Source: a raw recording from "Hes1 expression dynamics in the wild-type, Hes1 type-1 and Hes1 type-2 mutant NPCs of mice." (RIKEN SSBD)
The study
Hes1 is a transcriptional repressor that represses its own promoter. Knock-in mice with a shortened (type-1, intronless) or lengthened (type-2) Hes1 gene were made to alter the delay in this feedback loop, and crossed with mice carrying a luciferase reporter.

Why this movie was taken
It is the wild-type recording; there is one field per genotype, each filmed on a different day. Dissociated neural progenitor cells from mouse embryonic cortex (E12.5 or E14.5, unknown which) are kept at 37 C with bFGF and luciferin. Grey is bioluminescence from pHes1-Ub-luc, a destabilised luciferase driven by the 2.5 kb Hes1 promoter; cells are visible only while they emit light. 40x objective, 580 s exposures, one frame every 10 min for 19 h 14 min, no gaps, no recorded stimulus. Scale is uncertain (perhaps 1.5 µm per pixel). Frames are background-subtracted, smoothed and enlarged, at one fixed contrast; the brightest spots clip. Signal is weak: mottling is noise, tiny momentary specks may be cosmic rays, and a faint field-wide ring or disc, mainly early, is probably leftover background glow. Brightness cannot be compared with the other movies.

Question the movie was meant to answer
How does Hes1 promoter activity in individual wild-type progenitors behave over time, and how do cells compare with one another?

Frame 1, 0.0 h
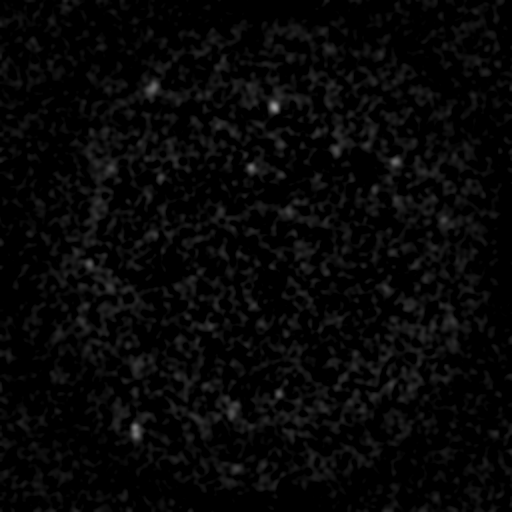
These progenitors from embryonic mouse cortex keep dividing under bFGF and carry a clock-like gene circuit. Notch signalling between neighbours activates Hes1, and Hes1 protein then returns to the nucleus and shuts off its own promoter. Hes1 mRNA and protein are known to last only about 20 minutes, so repression soon lifts and transcription restarts. The lag from transcription, splicing, export and translation makes the loop overshoot, and in other work it cycles about every 2-3 h. Hes1 pulses also periodically repress proneural genes such as Ascl1 and Neurog2 and the Notch ligand Dll1, which helps keep cells undifferentiated. The destabilised luciferase reports recent promoter firing, slightly delayed and averaged over each exposure of nearly ten minutes. This wild-type recording tests that rhythm with the natural gene length and delay.

At the start, promoter output is low and uneven: only about half a dozen scattered cells glow clearly above the noise, and a few more are doubtful. The emitters sit apart rather than lighting up as a group. Many silent cells are probably present, either in the repressed phase, poorly signalled after dissociation, or still taking up luciferin. One frame cannot separate cells at different phases from cells with permanently different expression levels.

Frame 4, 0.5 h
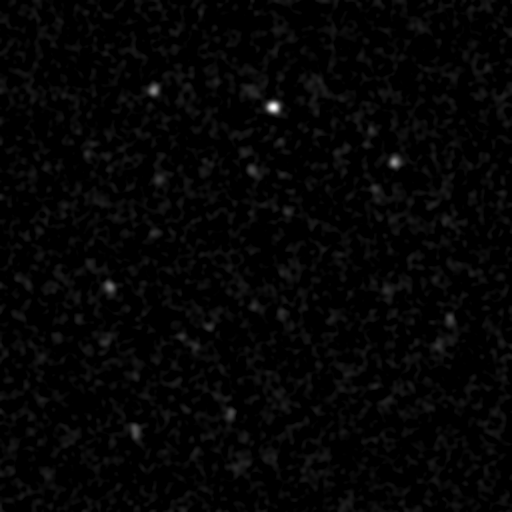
Individual progenitors are already changing Hes1 promoter output in opposite directions, as expected if each cell runs its own feedback loop without a shared phase. The brightest cell climbs steadily through the half hour, and the emitter on the far side of the field rises more modestly. Near the opposite edge, a cell barely above noise at the start becomes clearly visible, while a dimmer one close by fades almost to background. Both emit together midway, so this is two cells and not one that moved. The elongated emitter lower in the field also dims by the end.

In the rising cells, repression has probably lifted and new luciferase is accumulating. In the fading cells, transcription has probably been shut off and the unstable reporter is being degraded. Luciferin uptake could help the rises but would not explain simultaneous falls, though waning background glow may exaggerate loss of the faintest signals. Half an hour is too short to show a cycle.

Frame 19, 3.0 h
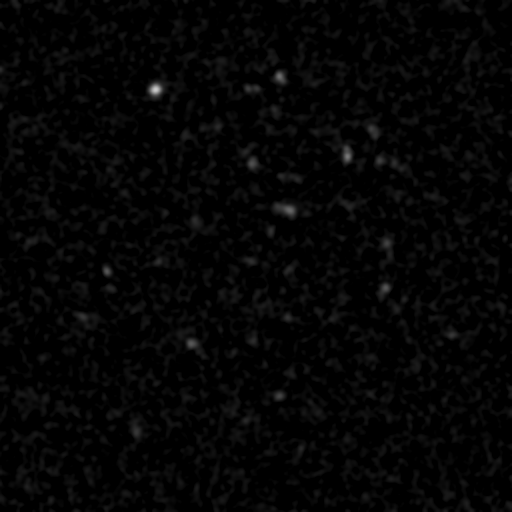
Individual progenitors are now completing pulses of Hes1 promoter activity, and their pulses remain out of step. The brightest cell stays high until about 1.3 h, then falls almost to background by roughly 2.7 h. The emitter on its far side also falls after 1.3 h, leaving two faint adjacent sources, possibly daughters or neighbours. Probably Hes1 protein has shut transcription off and the unstable luciferase is decaying, though death or loss of focus could also dim a cell.

The other upper cell does not simply strengthen: it brightens to about 1.5 h, loses roughly a third of its light by 2.3 h, then climbs again to become the brightest at 3.0 h. Such a shallow dip suggests repression that weakened transcription without silencing it. Several previously faint or silent cells emerge near the centre. Two touching cells lower down brighten together to about 2.2 h, then one fades before the other. They may be sisters or share Notch signalling, but their timing is not locked.

These 1-2 h switches fit the feedback loop, but no cell has yet shut off fully and fired again. The source that appears above the faded brightest cell is probably a neighbour, since both glow faintly at 2.7 h.

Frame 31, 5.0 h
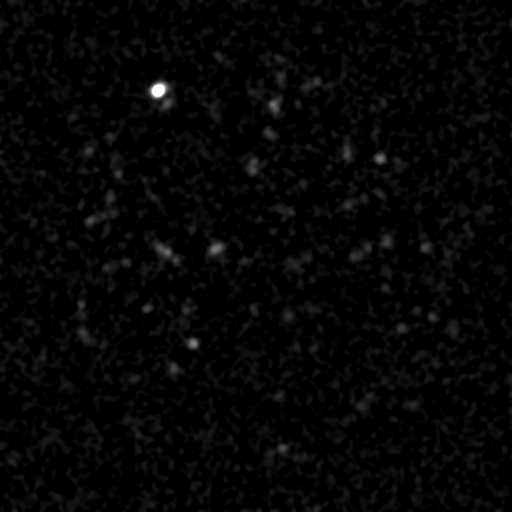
Progenitors continue to fire the Hes1 promoter in staggered pulses, and one of them now repeats, while another behaves differently. In the lower pair that peaked near 2.2 h, one cell has lost more than half of its light by about 4.0 h, then brightens again to nearly its earlier height by 5.0 h. It stays visible in the same place throughout, so this is the first clear second pulse, and the spacing of a little under 3 h fits delayed Hes1 feedback. A neighbour brightens during its dip and fades as it recovers, compatible with alternating Notch signals or independent clocks.

The dominant upper cell rises steeply by 3.3 h and stays bright through 5.0 h. Its repression may be weak or late, or its promoter drive unusually strong, and clipping could hide pulses at the top. The companion beside it from about 4.0 h is probably a neighbour; it peaks near 4.5 h and has weakened by 5.0 h, and no division is visible.

Elsewhere, the elongated central source fades after about 4.0 h. In a cluster of three nearby cells, one peaks near 3.7-4.0 h, a second near 4.0-4.3 h, and the third is most distinct at 5.0 h. Several new emitters near the left-centre suggest that other silent cells are now entering an active phase.

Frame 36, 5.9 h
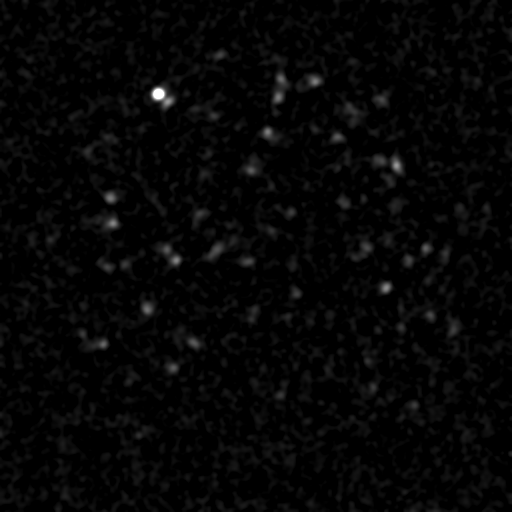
More progenitors enter an active Hes1 promoter phase, while others shut down, so the culture still has no common phase. Two neighbours at the left brighten almost together from about 5.4 h. A faint cell on the right becomes distinct from 5.5 h, at the place where an emitter peaked near 2.5 h, so this is probably its second pulse. Meanwhile the central emitter dims after 5.5 h, and the lowest cell sinks into noise.

Two adjacent pairs pass activity from one cell to the other. In the centre-left pair, the upper cell weakens as its partner strengthens; on the right, one cell dims as the next rises. That riser lies where the far-side emitter of the first hour faded, so it too may be firing again, although the cells there are too close together to be certain. Both members are visible midway, so these are not single moving cells. Alternating Notch signalling is possible, but independent clocks would also produce such handoffs, and the left pair rises in step instead.

The dominant cell still clips, but its saturated core shrinks slightly, so its output may be starting to fall. Its companion, which had dimmed around 5.0 h, doubles in brightness by 5.9 h while the dominant cell declines, supporting a distinct neighbour that is pulsing on its own.

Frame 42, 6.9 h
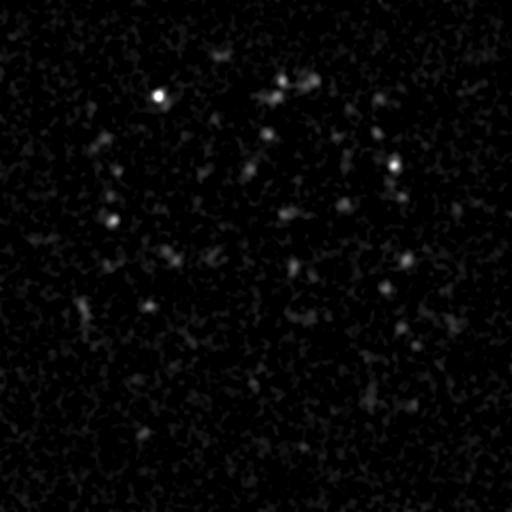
Progenitors keep switching between active and repressed Hes1 promoter phases, and one nearby pair has now drifted apart. The two left-hand neighbours that rose together have split: the upper one dims from about 6.2 h while the lower stays bright. Their shared onset therefore did not lock their phases, which weakens the case for tight coupling, though lateral Notch inhibition could also separate them.

On the right, the handoff completes: one cell climbs until about 6.4-6.5 h, then stays high, while its partner sinks into noise. Further down that side another cell brightens late, and two central cells also strengthen. Several lower-left emitters fade over the same hour, while an elongated source appears near them from about 6.4 h, either one stretched progenitor or two touching cells. These opposite changes argue against a field-wide cause such as luciferin supply.

The dominant cell's saturated core shrinks further and its companion weakens, consistent with delayed repression in the dominant cell, although it remains the brightest.

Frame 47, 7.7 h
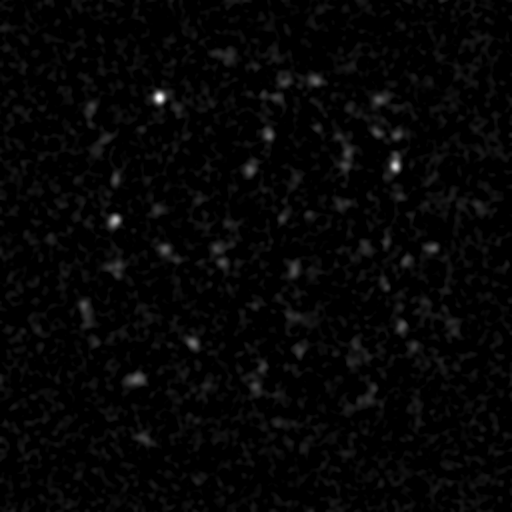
Repression and reactivation continue cell by cell. In the lower left, one progenitor falls almost to noise between 6.9 and 7.2 h while a cell further down rises, then stays bright. Both glow at 7.0 h, so this is not one cell moving. A third cell nearby reappears by 7.5-7.7 h: it lies where the lower pair's repeating cell peaked near 2.2 and 5.2 h, so this is probably the onset of its third pulse. On the right, one emitter fades by about 7.2 h and its neighbour more slowly, while another cell beside them appears from 7.4 h. The upper-central group also weakens gradually.

The quick fade implies an abrupt stop in luciferase production, since this kind of luciferase has a half-life of only about 10 minutes in other work. Slower declines could mean either that some transcription continues or that surviving reporter mRNA keeps being translated.

Neither leftover enzyme nor leftover mRNA plausibly explains the dominant cell: its promoter is almost certainly still firing more than four hours after its rise, although its saturated core keeps shrinking. Its companion is nearly lost, supporting independent regulation. The bright left and right cells also persist, so active phases differ widely in length.

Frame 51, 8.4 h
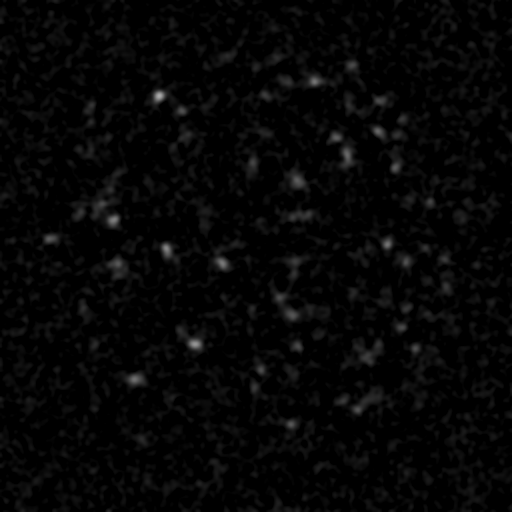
The three strongest emitters are now coming down while weaker progenitors take over, so long active phases also end. The dominant cell loses its saturated core by about 8.0 h, and the bright left and right cells dim too, the right one most steeply. Repression is probably catching up, but all three still glow after 40 minutes. With a reporter half-life near 10 minutes, either their promoters are turned down rather than silent, or surviving reporter mRNA is still being translated.

The best evidence for a running clock comes from the repeating cell in the lower left, which climbs to a third peak near 8.2 h. Its peaks at about 2.2, 5.2 and 8.2 h are roughly 3 h apart, at the slow end of the known Hes1 rhythm.

A faint source also appears beyond the dominant cell by 8.4 h. It could be the companion firing again, but it lies further out than the companion did at 5.9 h, so that cell has either drifted or been replaced by a neighbour.

Meanwhile, in another pair nearer the centre the lower cell strengthens as its upper partner fades, two central sources rise from about 8.0 h, and a new far-left emitter becomes distinct by 8.2 h. These rises argue against failing luciferin or focus as the cause of the falls.

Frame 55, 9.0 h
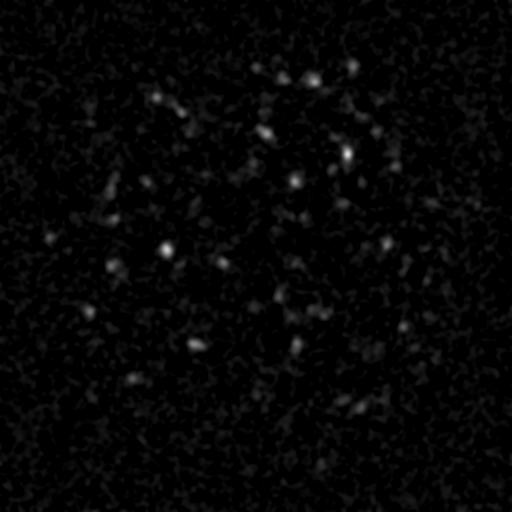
The formerly dominant progenitor continues into repression while others overtake it, so high Hes1 promoter output is a passing state even in the strongest cell. It dims from 8.4 to 9.0 h until it barely outshines the source beside it. Since about 7.5 h its light has halved only about every 50 minutes, several times slower than the roughly 10-minute reporter half-life, so its promoter is probably turned down gradually rather than silenced. The source beside it stays distinct, though I cannot tell whether it is the earlier companion or another cell.

Two other progenitors, one on the left-centre and one at the upper right, climb steadily and are now the strongest emitters. The upper-right one lies where a member of the three-cell cluster peaked near 4.0 h and faded by about 5.5 h, so it is probably the same cell in a second pulse, about 5 h after its first. Its fainter neighbour fades as it rises, compatible with lateral Notch inhibition or independent clocks. An upper-central cell emerges from near noise by 8.7 h, and a lower-left one strengthens by 9.0 h. Three cells along the top brighten roughly together, perhaps by chance, while a paired central source and the lowest emitter sink. Local coordination is possible, but the culture remains unsynchronised.

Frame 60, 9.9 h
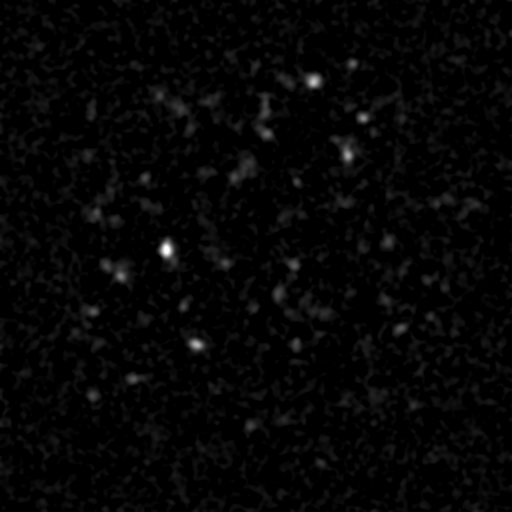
High Hes1 promoter output keeps concentrating in a few progenitors while others are repressed. The left-centre cell climbs until its core clips from about 9.5 h, so promoter firing probably still outpaces reporter decay, and further changes at its peak would be hidden. The upper-right leader instead passes its maximum near 9.0 h and dims modestly.

The formerly dominant cell is almost lost by 9.9 h. The source beside it outlasts it slightly, then also weakens, so its visible pulse lasted about 2 h, close to the known Hes1 period, whichever cell it is. The three top cells that rose together now separate: the middle one keeps brightening as its flanking neighbours fade, so their shared rise did not lock their phases.

On the left, one cell gives way to the neighbour just below it; both emit near 9.5 h, ruling out one moving cell. In the lower left, the repeating cell dips only slightly after 8.2 h before reaching its brightest near 9.9 h, so its third active phase is longer than the first two. A central cell declines over roughly 40 minutes, probably reflecting gradual repression, while another at the upper right emerges from about 9.5 h. These opposing changes again favour cell-by-cell control, with Notch alternation possible in the pair.

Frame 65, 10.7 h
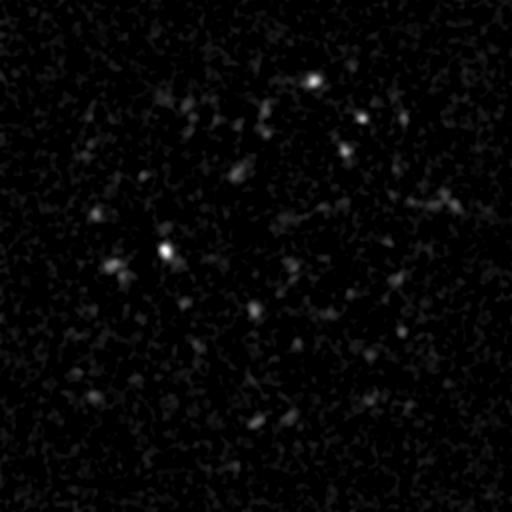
Repression removes one progenitor from the active set while others start new pulses, so the culture still has no common phase. The repeating cell below the left-centre leader dims step by step from 9.9 h and is almost in noise by 10.7 h, ending the third active phase seen at that spot. Hes1 has probably turned its promoter down; the fade is slower than the reporter alone would allow, so reporter mRNA or residual firing probably carried it for a while.

Over the same period a central cell rises from near noise at about 10.2 h, and two cells near the bottom of the culture brighten. In the left-hand pair that handed activity downward at about 9.5 h, the lower cell now weakens as the upper one recovers. This return handoff is what alternating Notch inhibition would give, though independent clocks would too, and a third source between them makes identity less certain.

The left-centre leader still clips, though its core is smaller by 10.7 h. The upper-right leader has dimmed to about two thirds of its 9.0 h peak, and the middle cell of the top row, still rising, has overtaken it. All three active phases exceed an hour, underlining how variable pulse length is between wild-type cells.

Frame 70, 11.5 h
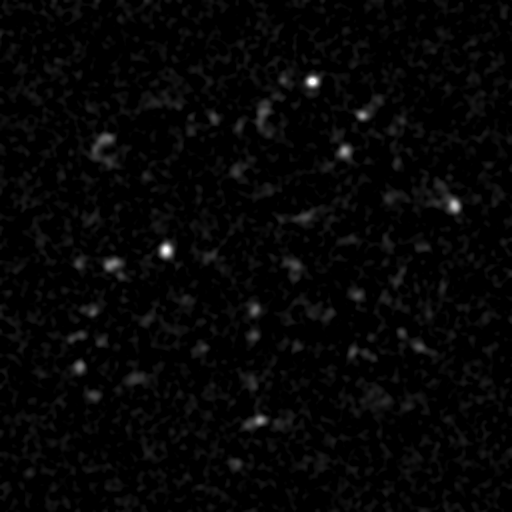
New Hes1 promoter pulses start from faint or silent progenitors, while the leaders remain in long active phases. At the far right, one member of a dim cluster climbs steeply from 10.9 h and is among the brightest cells by 11.5 h, while its neighbours stay faint or fade. Repression has probably lifted in that cell alone; lateral Notch signalling could favour one cell over its neighbours, but independent clocks would too.

At the upper left, an arc of emission builds from about 11.0 h. It could be several touching cells firing together, or one spread cell whose luciferase lies mainly outside the nucleus. A lower-left cell also rises, and a second emitter appears beneath the central cell, which dims only late.

Meanwhile, the far-left emitter fades into noise by about 11.2 h and the upper-central one weakens, probably under renewed repression. The left-centre leader is not simply constant: it dips until it barely clips at 11.2 h, about an hour after its first maximum, then begins to brighten again. Repression may have briefly gained ground without silencing the promoter. The top cell becomes more compact and intense by 11.5 h, while the upper-right cell stays at its reduced, steady level.

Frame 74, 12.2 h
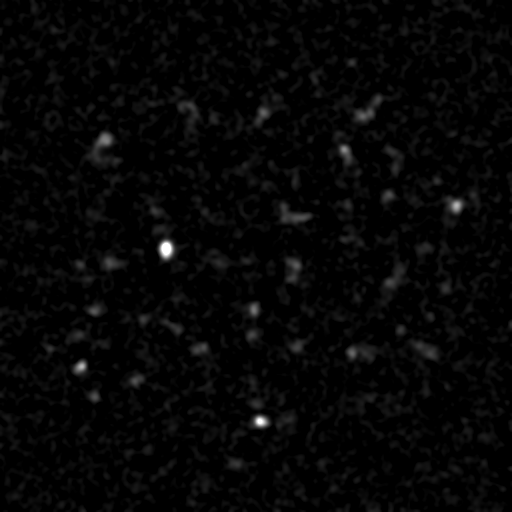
One long active phase ends abruptly while another strengthens. The top cell, which had risen gradually for several hours, is still bright at 11.7 h, dims sharply by 11.9 h and is lost in noise by 12.2 h. From 11.7 h its light at least halves every 10 minutes, as fast as the reporter is known to decay, so luciferase production must have stopped almost completely. Repression alone would leave reporter mRNA to be translated for a while, so this speed, together with the compact look just beforehand, also points to rounding into mitosis, when transcription and translation drop, or to death or detachment. No daughters are visible, and only a later return of light would favour repression. The upper-right cell below it keeps glowing, so the loss is specific to one cell.

Meanwhile the left-centre leader's saturated core enlarges about eightfold after its dip, so its promoter output is rising for a second time, nearly three hours after it first clipped. The lowest bright cell also climbs to clipping as the extension beside it fades, perhaps a neighbour shutting down or one cell rounding up. In the upper-left arc, one end brightens while the rest weakens, favouring separately regulated touching cells over one spread cell.

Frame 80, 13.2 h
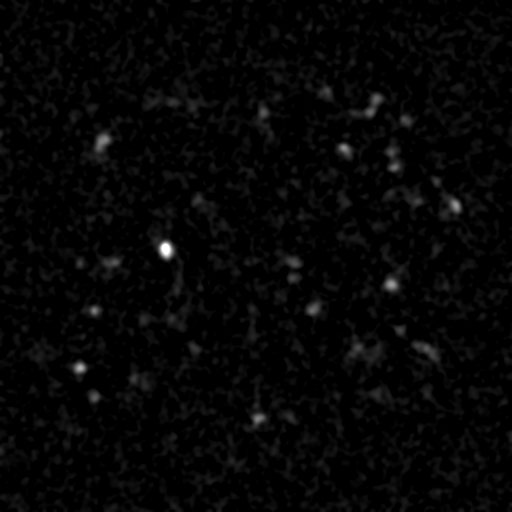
Repression ends one pulse soon after its peak, and the left-centre leader also passes its maximum. The lowest bright cell, clipped at 12.2 h, has dropped markedly by 12.5 h and then fades more gradually, remaining visible at 13.2 h. That fits Hes1 turning its promoter down, with residual firing or surviving reporter mRNA sustaining the rest. The emission beside it is now a separate faint source, favouring a neighbour over one cell rounding up.

An L-shaped central emitter sinks into noise between 12.5 and 13.2 h. Nearby, one cell fades after about 3 h of visible activity as another to its right appears at about 12.9 h; both glow then, so neither is simply the other relocated. Further right, a progenitor builds into a bright, compact source by 12.9 h, at a site that was also active near 2.5 and 6.2 h, so this may be its third active phase. A close pair emerges above it, probably as repression lifts.

The leader still clips, but its saturated core is largest near 12.4 h and has shrunk by about a third by 13.2 h. With its earlier peak near 10.2 h and dip at 11.2 h, this gives two maxima about 2 h apart riding on a high level: the promoter may be cycling without ever being fully repressed.

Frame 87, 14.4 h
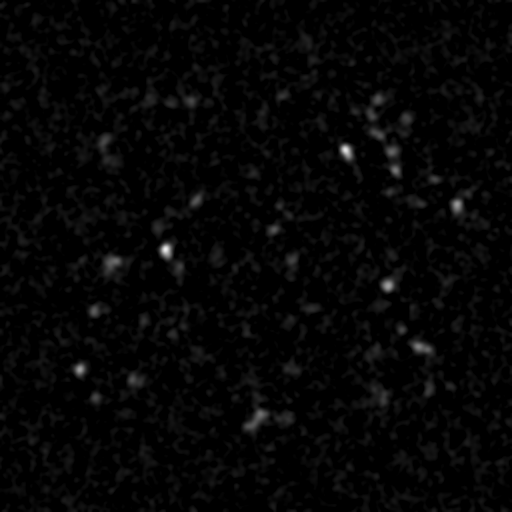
Repression is catching the left-centre leader as another progenitor rises to rival it. The leader's saturated core keeps shrinking and is gone by 14.4 h, after almost five hours mostly at clipping level, so its promoter is probably being turned down gradually. The upper-right cell climbs steadily from 13.5 h to near clipping by 14.4 h. It lies well away from the top cell lost at 12.2 h; it is the leader of 9 h, which dimmed to about half by 13.0 h but never went dark. Repression in it was therefore only partial, and this is a further rise from a raised level. The lost top cell has not returned, which slightly favours its death, detachment or lasting shutdown.

The remaining bright end of the upper-left arc fades, as does a central cell, while a left-hand cell strengthens. Further up in the centre, two adjacent sources emerge by about 14.0 h; the upper then sinks toward noise and the lower persists, suggesting separately timed cells, though both are faint.

The lowest cell becomes two-lobed by 14.0 h. A neighbour switching on, a stretched cell or a division could all explain this; no rounding is resolved beforehand, so division remains unproven.

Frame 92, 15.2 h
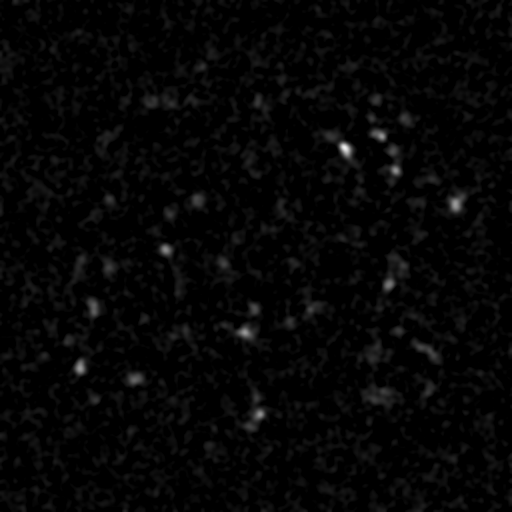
Repression is now clearly reducing the left-centre leader's promoter output after about five hours near or above clipping. The cell dims in steps from 14.4 h through 15.2 h, losing half its light roughly every 25 minutes, but it stays visible. This gradual loss suggests residual firing or surviving reporter mRNA, unlike the abrupt disappearance near 12 h. The upper-right leader reaches clipping at 14.7-14.9 h and is only slightly dimmer at 15.2 h, so the two cells' long active phases end independently.

Near the centre, one progenitor rises from noise at about 14.7 h to a distinct source by 14.9 h, then levels off. A smaller source appears just above it, where a cell was active from about 10.2 to 13.0 h, so this is probably that cell firing again after one to two dark hours. The near-simultaneous start could reflect shared Notch signals or chance.

The new cell is tapered, and a thin strand rises from the lowest pair around 14.9-15.0 h. Luciferase probably fills cytoplasmic processes, so some faint extensions beside bright cells may belong to those cells rather than to neighbours. On the right, an elongated source fades to a thin strand, while two lower-left cells strengthen.

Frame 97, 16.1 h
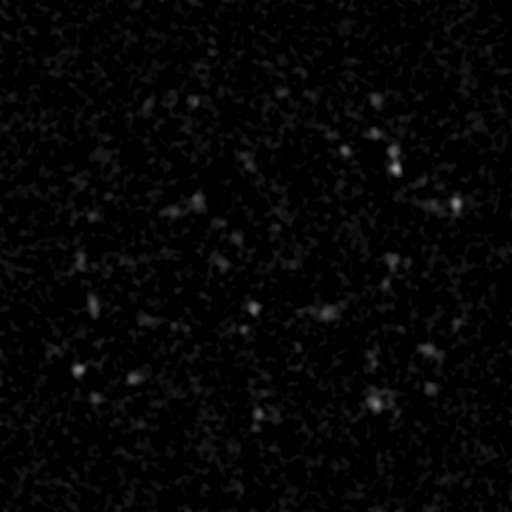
Repression has now caught both long-running leaders, so no progenitor remains at clipping level. The left-centre leader sinks into noise by about 15.9 h, ending more than seven hours of high Hes1 promoter output. The upper-right leader is still close to clipping at 15.6 h, then falls in each frame to a faint source by 16.1 h, halving about every 18 minutes. Its final rise from 13.5 h lasted about 2.5 h, close to the known Hes1 rhythm, but it came on top of light that had not gone out since about 8 h, so its whole active phase rivals the other leader's. Reporter production has probably dropped sharply, although death or loss of focus is not excluded.

In the central pair, the lower cell fades while its upper partner strengthens, both staying visible. They appeared together but have since diverged, so their shared onset did not lock their phases. A centre-right cell also builds from about 15.7 h, and a compact source brightens within a diffuse lower-right patch, probably one cell activating among weaker neighbours. These rises argue against a general loss of luciferin or focus.

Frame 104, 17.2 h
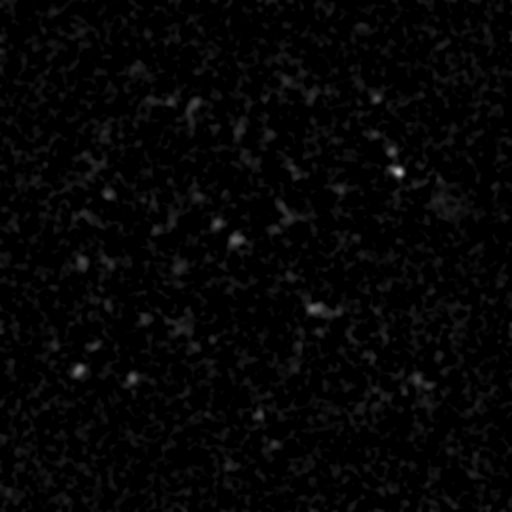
Repression ends several pulses at quite different speeds while a few progenitors fire more strongly. The compact lower-right source that brightened in the last interval fades with its patch from 16.2 h and is in noise by 16.7 h, a short pulse. The far-right cell weakens gradually and then drops out between about 16.7 and 17.1 h, ending an active phase of roughly six hours that began near 11 h. Phases this long are therefore not confined to the two former leaders. The upper member of the central pair sinks by about 16.9 h, so its visible phase, like its partner's, lasted roughly 2 h, close to the known Hes1 period.

In the upper-right pair, the lower cell becomes the brightest emitter as its neighbour weakens, compatible with lateral Notch inhibition or separate clocks. Two adjacent cells near the centre also strengthen from about 16.7 h. Overall, fewer cells are now active than at any time since about 3 h.

The centre-right emitter becomes two-lobed at 16.4 h; one lobe then brightens while the other dwindles to a tail. A neighbour taking over is likely, but one cell moving and trailing a luciferase-filled process would look similar, and division is unproven.

